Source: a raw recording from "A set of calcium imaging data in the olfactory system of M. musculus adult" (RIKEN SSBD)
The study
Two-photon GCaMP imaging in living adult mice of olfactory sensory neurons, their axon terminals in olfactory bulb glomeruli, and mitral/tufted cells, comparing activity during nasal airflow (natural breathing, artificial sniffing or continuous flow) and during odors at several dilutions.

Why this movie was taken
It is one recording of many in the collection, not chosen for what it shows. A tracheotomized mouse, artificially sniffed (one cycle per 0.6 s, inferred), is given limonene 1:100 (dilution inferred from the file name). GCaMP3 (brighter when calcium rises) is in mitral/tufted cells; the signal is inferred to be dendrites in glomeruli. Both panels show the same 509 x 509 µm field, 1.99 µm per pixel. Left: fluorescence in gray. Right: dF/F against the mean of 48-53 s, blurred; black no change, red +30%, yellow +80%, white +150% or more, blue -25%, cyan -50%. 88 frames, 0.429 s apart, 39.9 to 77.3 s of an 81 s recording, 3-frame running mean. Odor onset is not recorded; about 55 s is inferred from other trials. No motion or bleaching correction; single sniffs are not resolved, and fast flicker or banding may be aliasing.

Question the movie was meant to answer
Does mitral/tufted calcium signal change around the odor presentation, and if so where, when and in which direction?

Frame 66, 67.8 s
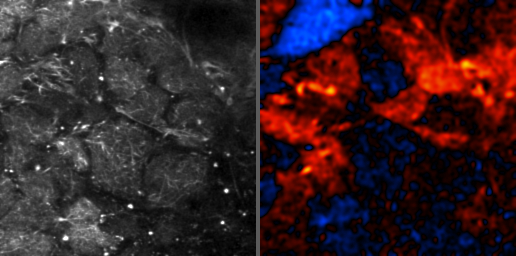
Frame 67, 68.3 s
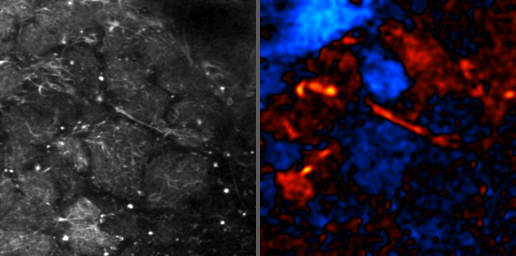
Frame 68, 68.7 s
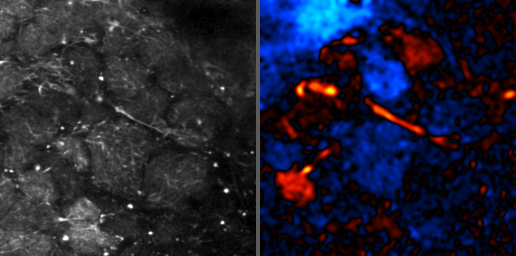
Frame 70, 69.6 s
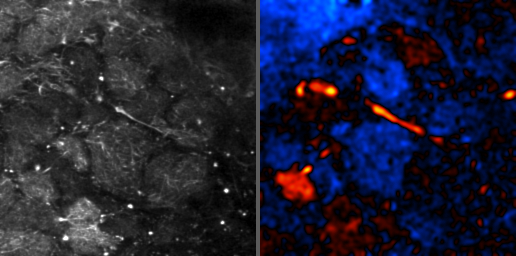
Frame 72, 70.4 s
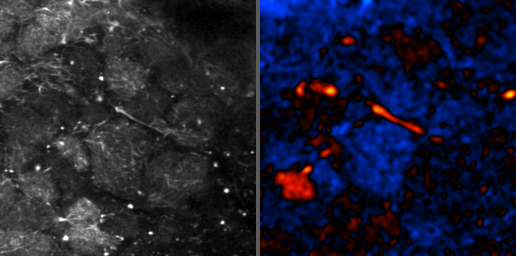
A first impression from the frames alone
An on-off glomerulus rises again at offset together with a process that appears to join it. Seen: this patch is strongly excited early, fades faster than the patches beside it to under 10% by 67.4 s, then climbs to nearly 30% at 68.7-69.6 s while its neighbours fall. A short oblique process leading from it brightens over the same frames. Both fade over seconds. Known: some mitral and tufted cells signal falling odor concentration (PMC6397952, cited in the notes). Inference: a whole glomerulus and a process apparently attached to it rising together, with neighbours falling, looks like delayed firing of one unit, perhaps rebound after inhibition that had quenched its early response. The notes say this recurs in a second limonene trial.

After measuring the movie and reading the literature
One smell-map unit fires again when odor ends
In two of two limonene trials in one mouse, one small processing unit of the smell centre responded when the odor arrived, faded during it, and brightened again as its neighbours switched off, while a thin fibre beside it had stayed bright throughout.

A glomerulus is the meeting point of sensory axons of one receptor type and the dendrites of their output cells. The decisive tests of the first reader's reading (varied odor duration, a structural channel, tracing in depth) cannot be run on these files; what follows is what the two trials show.

One lower-left glomerulus responds twice, in 2 of 2 limonene trials. In trial 8 it reaches 96% at 57 s, fades to 9% at 67.4 s, and climbs to 35% by 69.6 s as its neighbours collapse. The region was drawn on trial 7, so it was not chosen from the rise it measures. The rise is four times the largest pre-odor fluctuation, and 99% of core pixels take part. Trial 7 repeats it more weakly: about 21 to 40%, a rise 1.7 times the largest pre-odor one, without the deep trough. Across the field only this glomerulus and two small upper-left spots were excited at onset and rose at offset in both trials; the same search at nine other times found none. Drift is at most 0.3 px, and the color panel agrees. Averaging three frames blurs timing but cannot create a rise lasting seconds.

The process does not fit the description. The segment beside the glomerulus is active from odor onset and stays at 82-92% while the glomerulus fades. Its extra rise at offset, to 116%, exceeds pre-odor noise, but in trial 7 it was matched by a rise within the odor, and in trial 8's color panel it only regains its plateau. The next segment falls throughout. The two structures correlate at offset (0.80, 0.93) but less during odor (0.67, 0.26). One delayed unit is not supported, and attachment is unproven.

The likeliest account is an ON-OFF response at odor end. Its coincidence with the collapse of excitation and the release of suppression elsewhere is seen; that odor ended then is inferred. Release from inhibition is plausible and untested. Over-driven input recovering as concentration falls, or a flow change, remain possible.

The nearest paper opened, PMC8474650, reports ON and OFF responses in 28 of 500 mitral/tufted glomerular measurements, with no such complex dynamics in the input. Mitral OFF responses are known too (PMC4219419), and OFF latency that tracks duration was shown in juxtaglomerular cells (PMC3578271). The source paper was not found; Figure S4A-S4B may plot these data. What is left as new is small: a sustained process beside a fading, rebounding glomerulus, in one place, with the link between them unshown.

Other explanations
1. Falling concentration passes through an optimum, or over-driven sensory neurons recover (about 30%). For: fade during a strong odor. Against: PMC8474650 did not see such dynamics in inputs, under its own conditions. Needs dilutions or input imaging.
2. Airflow or valve transient at odor end (about 10%). For: no flow record, airflow-sensitive system. Against: almost everything else in the field falls.
3. Fixed delay from onset (about 7%). For: duration is the same in both trials. Against: coincides with collapse and recovery elsewhere.
4. Light from a neighbouring or out-of-plane process (about 5%). Against: all quadrants rise, sharp glomerular outline.
5. Motion, bleaching, display or averaging (under 3%). Against: drift at most 0.3 px, no repeated frames, gray and color panels agree.
6. For the process: a passing dendrite or cell unrelated to this glomerulus (about 50%). For: sustained time course and weak correlation during odor. Against: adjacency, shared decay at offset.

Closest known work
Nearest, passages read: PMC8474650. Two-photon imaging of M/T glomeruli in anesthetized mice: 28 of 500 glomerular measurements had both ON and OFF responses, 2 of 500 OFF only; such complex dynamics were not seen in the input. Same: ON-OFF response of an M/T glomerulus. Differs: 3 s repeated odor pulses, no process compared with its glomerulus in the passages read. Left as new here: only the mismatch between a sustained adjacent process and the fading, rebounding glomerulus, with attachment unproven.
PMC4219419 (passages read): mitral cells occasionally show off-responses; none in almost 1000 external tufted cell-odor pairs. Cells, not tufts.
PMC3578271 (passages read): juxtaglomerular OFF cells whose latency follows odor duration, the control missing here. Different cell class.
PMC6397952 (passages read): M/T cells responding to increments or decrements of concentration; this glomerulus does both.
PMC8127944 (passages read): M/T glomeruli in plumes; cites rebound after inhibition; its plume-tracking measures leave out onset and offset.
PMC3610170 (passages read): apparent offset responses from sniff bursts in awake mice; less relevant under imposed sniffing.
PMC8059884 (passages read): varied glutamate drive onto M/T cells; no offset burst in those passages.

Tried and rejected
Drift, duplicates, saturation: nothing that could make the rise. Spill from the process: far quadrants rise too. Display gamma: color panel agrees for the glomerulus. Averaging: a 3-frame mean spans 1.3 s and can blur or shift onset by about one frame, but cannot make a rise that builds for 1.3-2.2 s and half-decays in 2.6-3.0 s; spatial blur cannot make a 670 px area rise while its ring falls. The excerpt spans baseline to 77.3 s, so trimming does not create it. One process rising along its length: rejected, distal part falls. Seed map: also highlights structures that merely fall, so no evidence of connection. Process surge as an offset-specific event: not secured, since trial 7 has an equal rise during odor. Within-glomerulus pixel maps: early and offset patterns correlate 0.65, which does not separate cell populations.

